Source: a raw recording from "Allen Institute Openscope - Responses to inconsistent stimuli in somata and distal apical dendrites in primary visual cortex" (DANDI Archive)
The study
Head-fixed mice on a running disc were habituated to repeating visual stimuli, then shown occasional inconsistent events during two-photon imaging of primary visual cortex. Each mouse was imaged in one of four planes (cell bodies or distal apical dendrites, layer 2/3 or 5) to compare responses to pattern violations and how they change with experience.

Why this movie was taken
It is one excerpt of many, not chosen for its content. Awake male mouse 412933 (Cux2-CreERT2;Camk2a-tTA;Ai93, 97 days old), session 5 of 6 deposited; layer 2/3 distal apical dendrites, 50 µm deep (a few cell bodies possible). GCaMP6f brightens when calcium rises. Left: fluorescence. Right: rise above each pixel's median in this clip, black 0% to white +66%, dim pixels damped. Pixels 1.04 µm; 160 frames over 47.58 s, about 0.3 s each (9 raw frames averaged), so faster changes are blurred. Smoothed, motion-corrected by the authors, single plane. Images A, B, C, D then grey, 0.3 s each, repeat every 1.5 s (first A at 0.4 s); mean orientation varies between repeats. An inconsistent image replaces D at 16.3 and 17.8 s. Recorded running velocity is 0 throughout; pupil 0.39-0.46 mm.

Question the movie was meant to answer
Where and when does dendritic fluorescence change during the sequences, and does any change relate to the inconsistent images?

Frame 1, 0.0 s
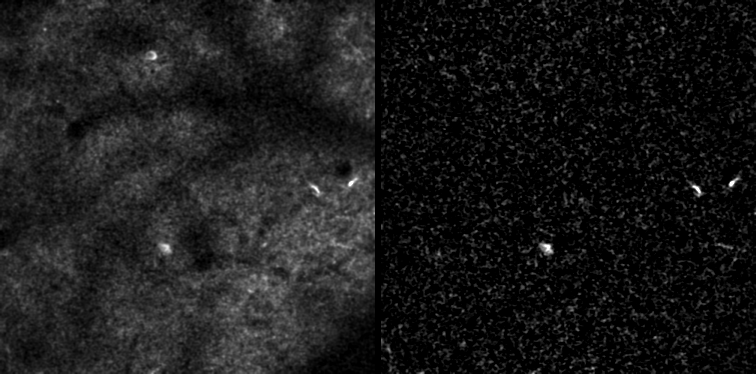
These are the distal apical tufts of layer 2/3 pyramidal neurons, about 50 µm below the pia in visual cortex. Their thin branches receive long-range input, including feedback from higher areas, while feedforward visual drive arrives mostly closer to the cell bodies. Calcium enters through NMDA receptors and voltage-gated channels during synaptic input, local dendritic spikes or back-propagating action potentials, and GCaMP6f reports it without saying which source acted. The experiment asks whether these branches respond differently when an expected D image is replaced, as predictive accounts of cortex suggest they might.

At this moment the regular sequence is around D and the start of grey, and the animal is still. Activity is sparse: two short dendritic segments beside a small dark vessel profile, plus one compact structure farther away, stand well above their own medians, and a faint thin process may be weakly active. The compact structure could be a small cell body or a thick dendrite crossing the plane. The two segments may belong to one neuron, but a single plane cannot show their connection. A ring-like profile elsewhere is bright yet unchanged, so its brightness reflects steady fluorescence rather than a current calcium rise. Most of the neuropil is quiet, with blood vessels probably making the dark bands.

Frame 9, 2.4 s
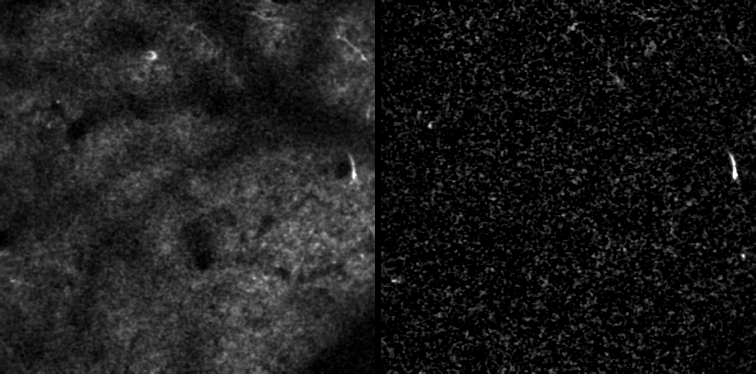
Activity passes from one small set of tuft branches to another, each calcium rise brief and confined to a few segments. The first pair of segments stays active at 0.3 s, weakens at 0.6 s and is back near baseline by 0.9 s. The compact structure dips sharply at 0.3 s, brightens again at 0.6 s as A gives way to B, and is nearly gone by 1.2 s, so it was re-excited rather than simply clearing; this does not tell a small cell body from a crossing dendrite. Around 1.5 s, in the D-to-grey period, thin processes near one edge of the field brighten. A longer oblique branch nearby peaks at 1.8 s, as grey gives way to A, together with a short segment beyond its end, and both are near baseline by 2.4 s. A different segment beside the small round vessel is on at 2.1 s and stronger at 2.4 s, during B.

Most signals clear within about half a second, consistent with short calcium entry followed by extrusion and GCaMP6f unbinding. One micrometre-scale spot lasts from 0.3 to about 1.5 s, perhaps a spine or a dendrite cut across, receiving repeated input. Simultaneous segments may share a neuron. With different branches active in each cycle, stimulus locking cannot be judged yet.

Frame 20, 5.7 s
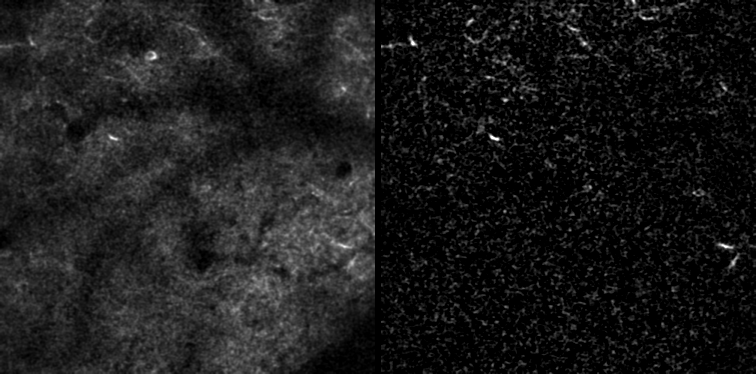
The tuft passes through a sparse spell and then, at 5.7 s as C gives way to D, many branches brighten together, the most widespread activity so far. The segment beside the small round vessel that was strong at 2.4 s is off by 2.7 s. At 4.2 s, also at the end of C, an upright process, spots and a thin process beside the large vessel rise weakly together. At 4.8 s, as A begins, the two segments that were active at the start of the clip light up again together, with a small curved segment far away; the pair is still strong at 5.1 s and nearly gone by 5.7 s. Two segments rising together twice supports a shared neuron or shared input.

At 5.7 s the curved segment returns with several separate segments far from one another and thin processes in the distant neuropil. Diffuse fluorescence in that distant region had already been rising since 5.1 s, and the steady ring and static background change no more than noise, so coincident calcium rises in several branches are more likely than a shift in depth. Such spread suggests coincident input to several neurons, or back-propagating spikes filling their tufts, rather than one local dendritic event.

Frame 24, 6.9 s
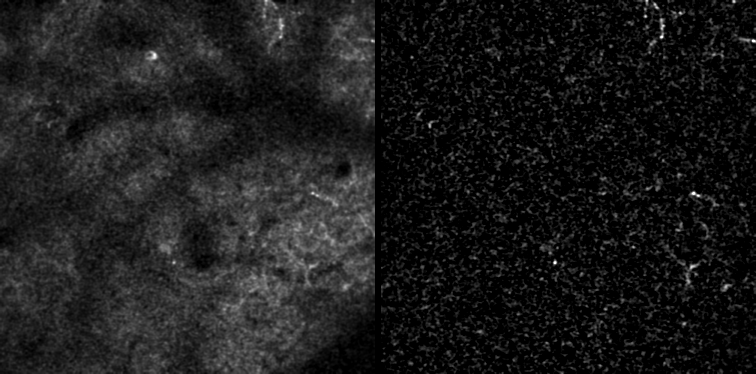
The tuft drops back to sparse activity, and then a different group of branches builds up over about 0.6 s. Most of the branches that lit up at 5.7 s have faded by 6.0 s, during D; two short segments persist through that sample, one of them still rising, and are gone by 6.3 s. This fall, staggered between segments while the steady ring and vessels stay the same within noise, is what calcium clearance in separate branches would look like, so the 5.7 s burst reads as real activity.

The new activity begins around 6.3 s. A beaded branch starts as a weak spot as grey gives way to A, strengthens during A and remains strong in B. Elsewhere, two adjacent spots come first and a thin process appears beside them by 6.9 s, when a forked segment also brightens. The beads may be spines or uneven dendritic calcium, though axonal boutons are possible. The first sample spans the end of grey and the start of A, so it cannot say whether A triggered the build-up.

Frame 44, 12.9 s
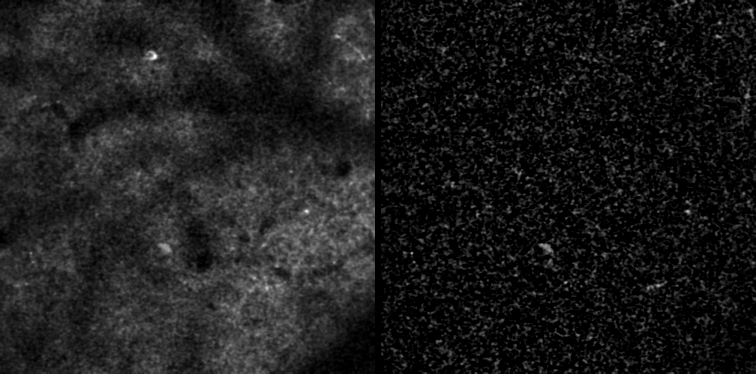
The tufts fire in brief episodes separated by silence, and some of the same branches return. The forked segment is off by 7.8 s and the beaded branch fades, while the two adjacent spots stay bright until about 8.7 s. At 8.1-8.4 s the segment hugging the small round vessel lights up again, starting as A gives way to B, as it did at 2.1 s. At 10.2-10.5 s, in D, the oblique branch with the segment beyond its end and the familiar pair of segments are all strongly active, then silent by 10.8 s. Recurrence of the same combinations suggests each is part of one neuron's tuft or receives common input.

A compact profile beside the large vessel is brighter at 9.6-9.9 s, at its median at 10.8 and 12.0 s, then brighter again at 12.9 s. Its breadth suggests a small cell body or a thick crossing dendrite.

Beneath these sparse events the diffuse neuropil does follow the images: in each cycle so far its fluorescence is about 1-5% higher during B and C than around grey and A. Summed activity of many unresolved processes can show a drive that single branches express only occasionally; in other V1 recordings neuropil responds more reliably than cells (PMC5519560). No inconsistent image has appeared yet, so this is the baseline for comparison.

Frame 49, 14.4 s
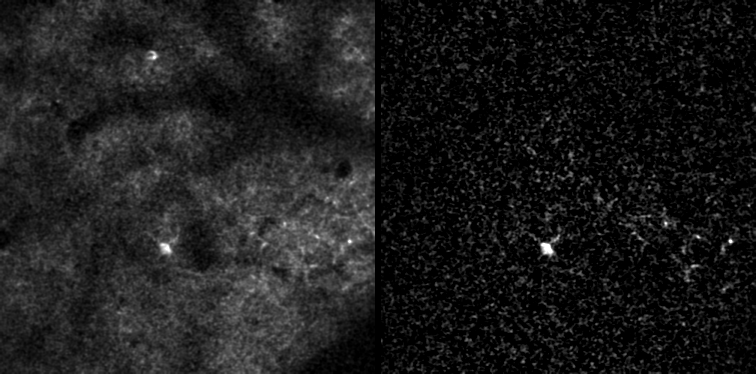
The most strongly active structure is now the compact profile beside the large vessel. It was off from 13.2 to 13.8 s, reappears at 14.1 s as A gives way to B and is about twice as strong at 14.4 s, with a thin process leaving it. The joint brightening suggests one neuron, either a small cell body with a dendrite or a thick dendrite at a branch point. Its build-up over two samples probably reflects repeated spikes or sustained dendritic input.

The first sample spans the end of A and the start of B, so a lagging response to A, a response to B, or activity unrelated to the images all remain possible.

Other tuft branches were active first: at 13.2 s, as C gives way to D, several widely separated segments light up briefly, and most have faded by 13.5 s. They are the same segments that burst together at 5.7 s, at the same point in the sequence. The repeat, with the steady structures unchanged, strengthens the case that 5.7 s was real activity and hints that this set prefers late C. At 14.4 s the forked segment, small spots and thin processes also rise in distant neuropil, perhaps from shared input. All this still precedes the first inconsistent image.

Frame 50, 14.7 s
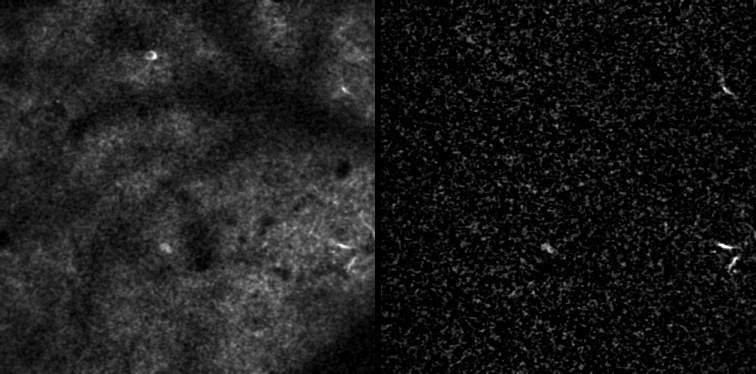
Activity hands over from the compact profile to branches elsewhere in the tuft layer. The profile loses about two thirds of its signal and its attached process within 0.3 s, and the distant spots vanish, while two neighbouring segments and a third farther away appear as C gives way to D.

GCaMP6f can decay this fast after a brief calcium entry, and the steady ring and vessel outlines differ from the previous sample by no more than noise, so a change in depth is not needed to explain the handover. The three new segments belong to the set that lit up together at 5.7 and 13.2 s, again late in C. One lies next to a spot that was bright at 14.4 s, so calcium may have spread along that branch, or the spot may be a separate process.

Three episodes at the same point of the cycle suggest these branches favour C or the C-to-D change, perhaps because their input is driven by the position of C's patches. Most C presentations left them silent, so the preference is conditional, possibly on the mean orientation, which varies between repeats.

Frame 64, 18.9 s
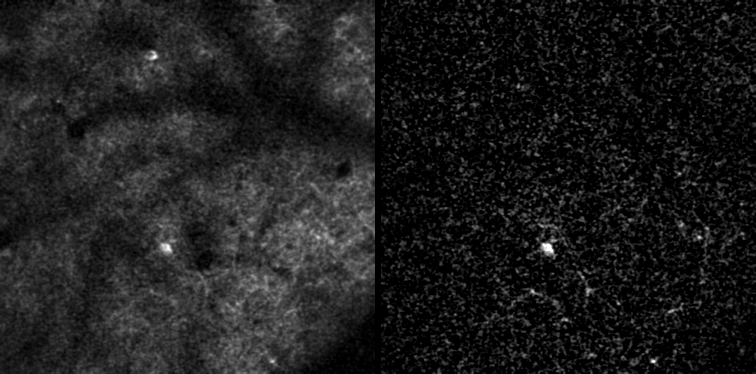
The tufts show no visible response to either inconsistent image. The 14.7 s branches are off by 15.3 s, when the small curved segment is active with a neighbour in grey, and the segment hugging the small round vessel is active at 15.6-15.9 s, in A and B. Every sample that overlaps the first inconsistent image or directly follows it, from 16.2 to 16.8 s, is silent. So are those at 17.7 and 18.0 s around the second; at 18.3 s, in grey, only a thin process and a short branch rise weakly. The diffuse neuropil signal does not rise at these moments either, and its usual B-to-C pulse was already unusually weak in both of these cycles before the unexpected image came on. Many ordinary D and grey periods are equally quiet, so the silence is not itself a response.

A forked branch and several separate spots brighten at 17.4 s, in B, before the second inconsistent image, so that image cannot have caused them.

By 18.9 s, in B to C of the next cycle, the compact profile is strongly active again, with faint processes elsewhere, and the neuropil pulse is the largest of the clip so far. This could be recovery with a new orientation, a brain-state change, or a delayed effect of the violation; one cycle cannot say.

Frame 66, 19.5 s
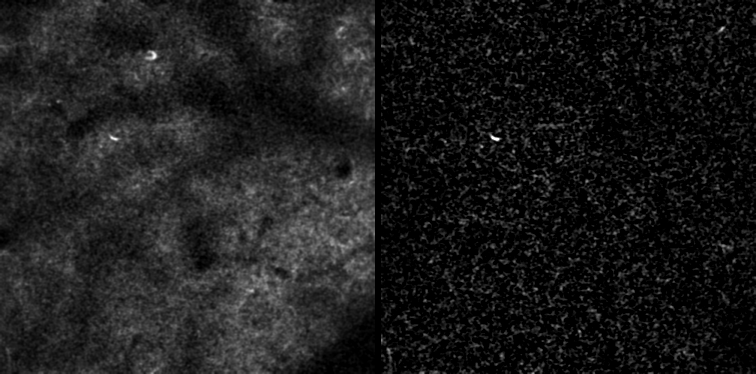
The tufts drop the B-period activity quickly and pass to two other small sites, without a field-wide branch response. By 19.2 s, in C, the compact profile has lost about two thirds of its signal, reaching its median by 19.5 s, and the thin processes active with it at 18.9 s are lost in background. This graded fall fits calcium clearance in a structure with short-lived spiking or dendritic input. One distant spot persists through 19.2 s, perhaps a spine or a dendrite cut across.

A short oblique process near the edge of the field lights up at 19.2 s and is weaker at 19.5 s, when the small curved segment becomes strongly active elsewhere. This segment has been active before, at 0.3, 4.8, 5.7, 13.2 and 15.0 s, always in the later part of the cycle or as A begins, so a recurring input is likely. The moment falls in the first regular D after the two inconsistent images, but activity of this segment in earlier ordinary cycles means the return of D need not have caused it.

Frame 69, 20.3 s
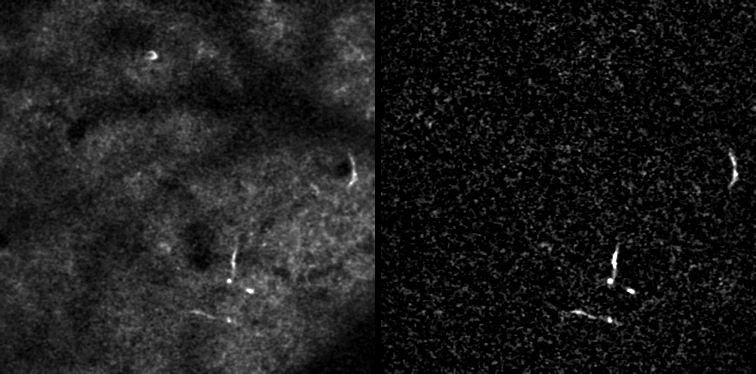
Activity now builds in a local group of tuft branches, while the familiar pair of segments beside the small round vessel comes and goes. The pair lights up by 19.8 s, at the change from grey to A, as it did at 4.8 s. By 20.3 s one segment is nearly gone and the other is fading, while the neighbouring segment hugging the vessel switches on at 20.0 s and strengthens at 20.3 s, in A to B. That segment was active alone at 2.4, 8.1 and 15.9 s, each time starting between A and B, so it is probably a separate branch keeping its own preferred moment rather than calcium spreading along the pair.

Near the large vessel an upright process, a round spot, a compact segment and a thin process ending in a spot appear together at 20.0 s, in A, and mostly strengthen by 20.3 s, in B. The same set rose weakly at 4.2 s, late in C. Their fixed positions and common timing suggest back-propagating spikes or shared input in one neuron's tuft.

The long oblique branch and the segment beyond its end rise weakly together at 19.8 s, then fade. Nothing links this burst to the inconsistent images, now over two seconds past.

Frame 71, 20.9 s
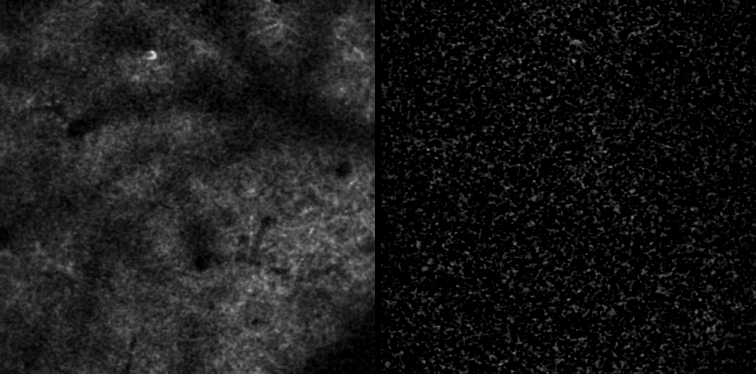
The tuft layer falls silent almost at once. The whole local group, and the segment along the small vessel, drop from strong activity in B at 20.3 s to a small remainder by 20.6 s, in C, and to their medians by 20.9 s, in D. Nothing replaces them, so this regular D draws no visible response from these branches.

The bright members lose roughly four fifths of their signal in one sample and most of the rest in the next, in place, while the steady ring and the vessels change no more than noise. That course fits rapid extrusion and fast GCaMP6f unbinding after a brief calcium entry that stopped everywhere together, as it would if spikes invading one neuron's tuft ended. The simultaneous stop supports the reading of the group as a single neuron or a set with common input.

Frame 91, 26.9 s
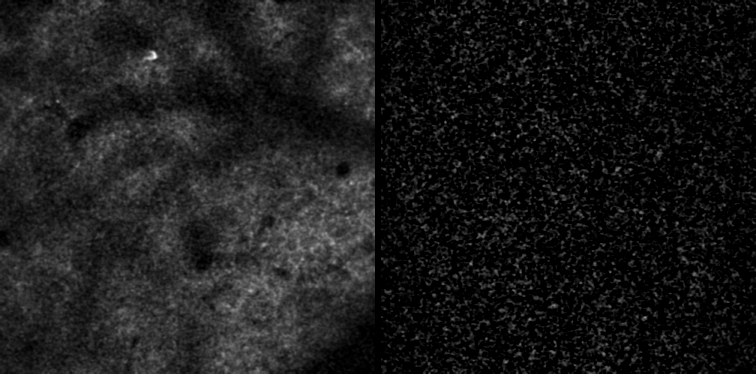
The tuft layer gives two more bouts of activity and then winds down to near silence. At 21.5-21.8 s, in A to B, a forked branch with a long faint process, several separate short segments and a process beside the compact profile are active together, from shared input or spikes invading several tufts. The fork was also active in B at 6.9, 14.4 and 17.4 s. At 22.1 s, as C ends, the compact profile itself peaks, among the strongest signals of the clip so far; its attached process leads it by a sample or two, which would suit dendritic input preceding spikes, though the process may also just be briefer. The profile fades over 0.6 s and brightens again more weakly at 23.0-23.3 s, in A to B.

At 23.6 s, in C, the local group beside the large vessel rises weakly, with its compact segment brightest. One short curved segment lights strongly at 23.9 s, in D. From 24.2 to 26.0 s hardly any branch rises, and nothing clear is active at 26.9 s.

Regular images continue while the branches fall quiet, so the sequence alone does not drive them in every cycle; changing orientation, input or brain state may decide which cycles succeed.

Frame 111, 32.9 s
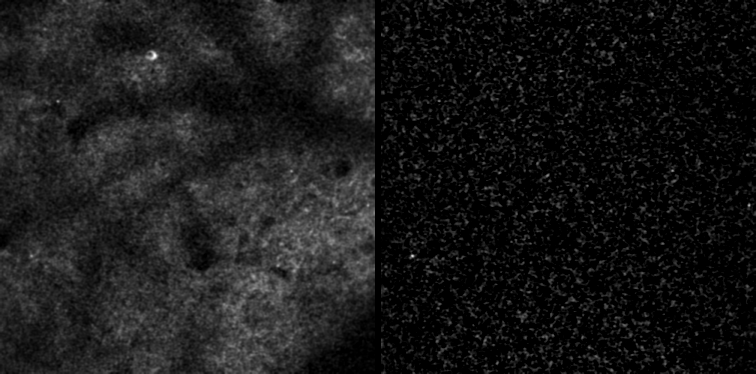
Single tuft structures now take turns against a mostly silent layer. The oblique branch near the edge of the field and the segment beyond its end rise together at 27.2 s, in grey to A, peak at 27.5 s, are weaker in B at 27.8 s and back to baseline by 28.1 s. Both return at 28.7 s, again in grey to A, and fade by 29.3 s. The full fall in between shows renewed input rather than slow clearance, and their common course suggests one neuron. At 28.4 s a different long, thin branch with a crossing process lights for a single sample.

At 29.6 s, as C ends, the compact profile brightens strongly, and the local group beside the large vessel rises weakly in the same sample; the group is off by 29.9 s while the profile takes until about 30.2 s to clear. The profile's onset in late C, like that at 22.1 s, speaks against a strict preference for B. A few short processes rise weakly around 31.1-31.4 s, and by 32.9 s only tiny spots remain, perhaps spines or branches cut across.

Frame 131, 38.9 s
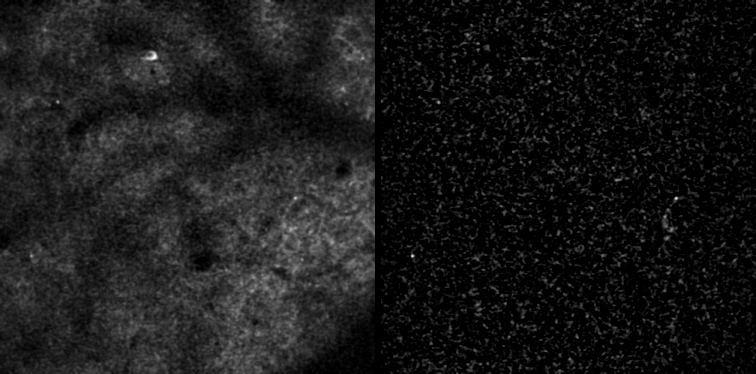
Activity in the tuft layer stays sparse, with a different branch taking its turn in nearly every cycle. In B at 33.8 s the curved segment hugging the small round vessel is active and is gone by 34.4 s; its earlier episodes also began between A and B, so it seems to keep a preferred moment in the sequence. At 35.9 s, in D, a short segment beside the steady ring brightens and peaks at 36.2 s, in grey, when two distant short segments flash with it; it is off by 36.8 s. Such short-lived rises fit local dendritic input or spikes in single neurons, each cut by the plane along only a short stretch.

The two adjacent spots last seen around 6.3-8.7 s are active again from 36.2 to 37.1 s. At 37.1 s, in C, the local group beside the large vessel rises weakly together once more, as it did in late C at 4.2, 23.6 and 29.6 s. At 38.6-38.9 s, in C to D, a faint beaded process ending in a brighter spot rises.

The branches thus fire in few cycles, but some do so at similar phases, which suggests image-dependent input that succeeds only occasionally.

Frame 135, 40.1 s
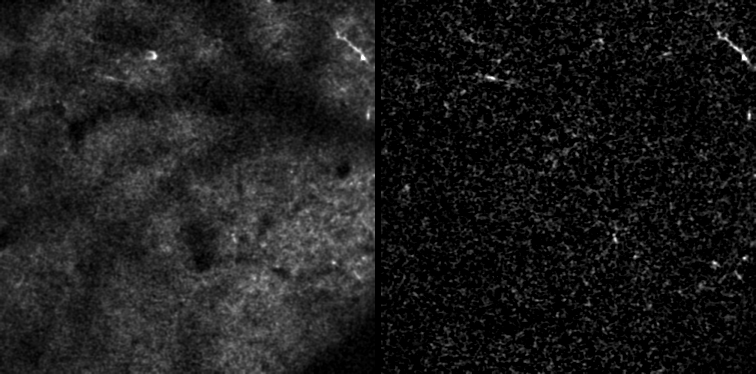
The tuft layer goes from silence to a multi-branch burst within about 0.6 s. The beaded process is gone by 39.2 s, and grey and A draw nothing. In B, at 39.8 s, a thin process near the edge of the field rises, with a weaker one near the steady ring. By 40.1 s, as C gives way to D, the first is breaking into spots and the second has strengthened, while the distant oblique branch becomes strongly active along its length, brightest at a swelling that may be a branch point or a bend in the plane. The short segment beyond it rises too, as it did with this branch at 1.8, 10.2, 27.2 and 28.7 s.

The oblique branch was already faintly visible while inactive, so it did not simply move into focus; a dendritic spike or back-propagating spikes would fill it this fast. The simultaneous distant rises suggest shared input. This branch and its partner started around the change from grey to A in most earlier episodes but late in C at 10.2 s and now, so they show no single preferred image.

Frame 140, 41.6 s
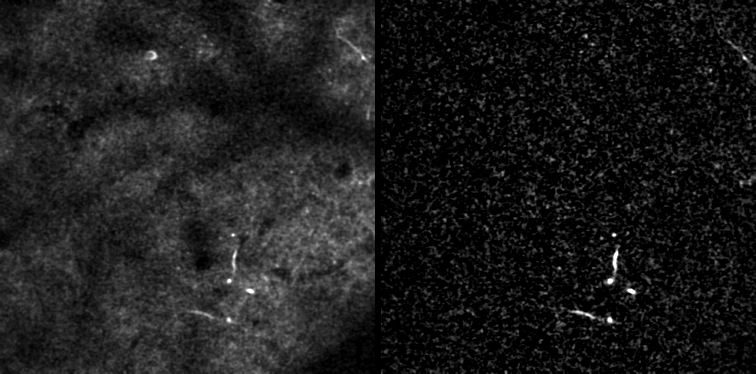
A neighbourhood of tuft branches beside the large vessel fires together again. At 41.6 s, as C ends, an upright process, round spots, a compact segment and a thin process ending in a spot rise strongly within one sample, in the same arrangement as the 20.0-20.3 s burst and the weaker rises at 4.2, 23.6, 29.6 and 37.1 s. Such repeated co-activation suggests branches of one neuron invaded by back-propagating spikes, or neurons sharing input. All but the 20.0 s episode, which began in A, started late in C, so the group appears to favour that part of the sequence even though most cycles leave it silent.

Before this, the oblique branch peaks at 40.4 s, in D, and nearly fades by 41.0 s. The short segment beyond it follows the same course, supporting a common neuron; the branch's faint return at 41.6 s may be renewed input. Two small spots, perhaps spines, outlast both. The curved segment hugging the small round vessel flashes at 41.3 s, in B. Its five earlier episodes also began between A and B, which makes an image-dependent input likely, though only some cycles evoke it.

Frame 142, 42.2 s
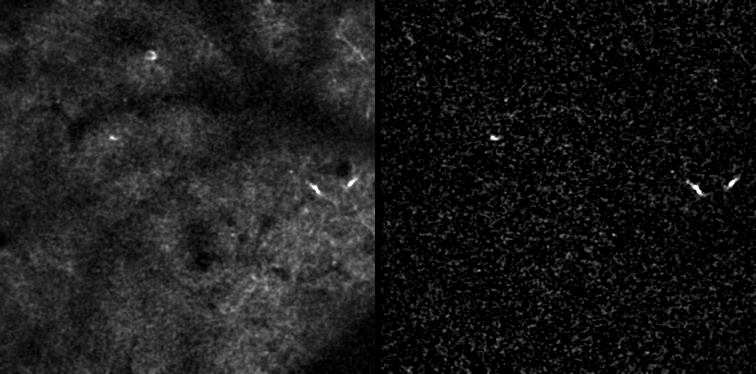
The branches beside the large vessel shut down in about half a second, and other segments then take over in grey. In D at 41.9 s the upright process, its spots, the compact segment and the thin process are still weakly active in place, while the end spot has nearly gone; by 42.2 s the group is essentially at its medians. This graded fall fits calcium extrusion and GCaMP6f unbinding after a brief entry, and matches the fall after the 20.3 s burst.

At 42.2 s, as grey gives way to A, the two short segments beside the small round vessel and the small curved segment far away become strongly active together, none having risen at 41.9 s. The pair is the one seen at 0.0, 4.8, 10.2 and 19.8 s, always with both members on. The curved segment is not the compact structure of 0.0 s; it is the one that flashed near the pair's activity at 0.3, 4.8 and 19.5 s, so these branches probably share some input, although it is often active without them. Onset around the grey-to-A change, as in two earlier episodes, could be a delayed response to D, a response to the new cycle, or spontaneous.

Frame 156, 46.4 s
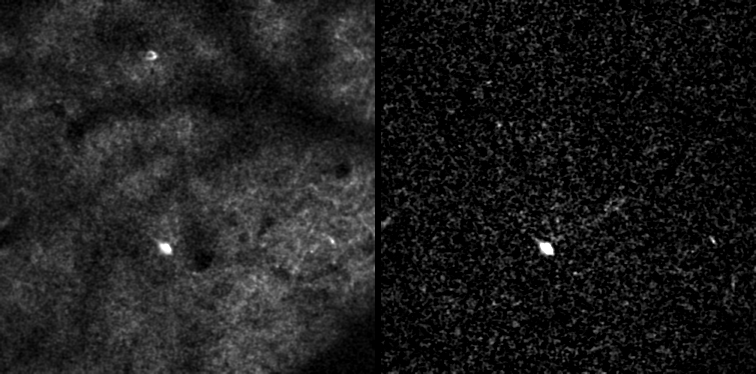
The tuft layer lets its 42.2 s activity lapse, stays sparse for several cycles, then activates one compact structure very strongly. The pair by the small round vessel peaks at 42.5 s, in A, and is still bright in B at 42.8 s, while the distant curved segment has faded, so a shared onset did not mean a shared time course. Longer calcium entry or renewed input could sustain the pair. Two small spots join nearby at 42.8 s, perhaps spines or branches cut across, but all are gone by 43.7 s.

At 44.6 s, in C to D, several separate thin processes flash briefly and are nearly gone by 44.9 s. At 45.5 s, in A, the pair returns at about half strength, again shortly after the curved segment rises weakly.

By 46.4 s, in D, the compact profile beside the large vessel, the structure followed throughout, is brighter than at any earlier time, with a short process leaving it, after silence in B at 45.8 s. Strong spiking or dendritic input is likely. Its episodes have now begun anywhere from the A-to-B change to D, so it has no narrow preference for B. The distant short segment and faint process may be coincidental.

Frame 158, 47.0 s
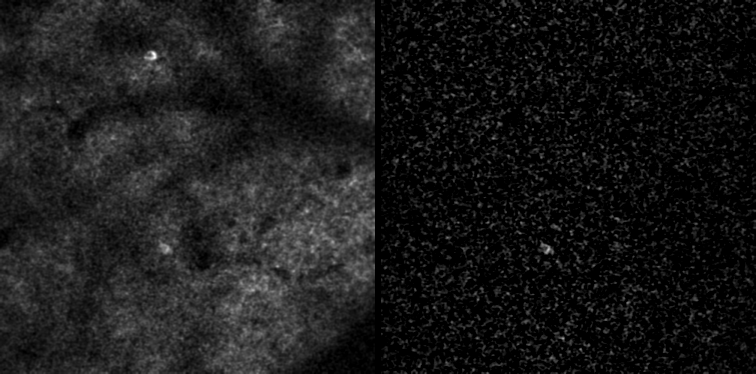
The compact profile beside the large vessel is clearing its calcium, and no other branch takes over. It fades in place from very bright in D at 46.4 s to smaller but still strong in grey, then to a weak, uneven patch by 47.0 s, in A. Its attached process and the distant short segment are already lost at 46.7 s. This graded fall, to about two thirds and then under a quarter of its peak, fits calcium extrusion and GCaMP6f unbinding after a burst of spikes or strong dendritic input. Thin processes have more membrane for their volume and generally clear calcium faster, so the order is compatible with a small cell body or thick dendrite feeding a thin branch, though the process was also much dimmer to begin with.

A draws no new activity from the branches, and the diffuse neuropil signal is low, as is usual in this part of the cycle.

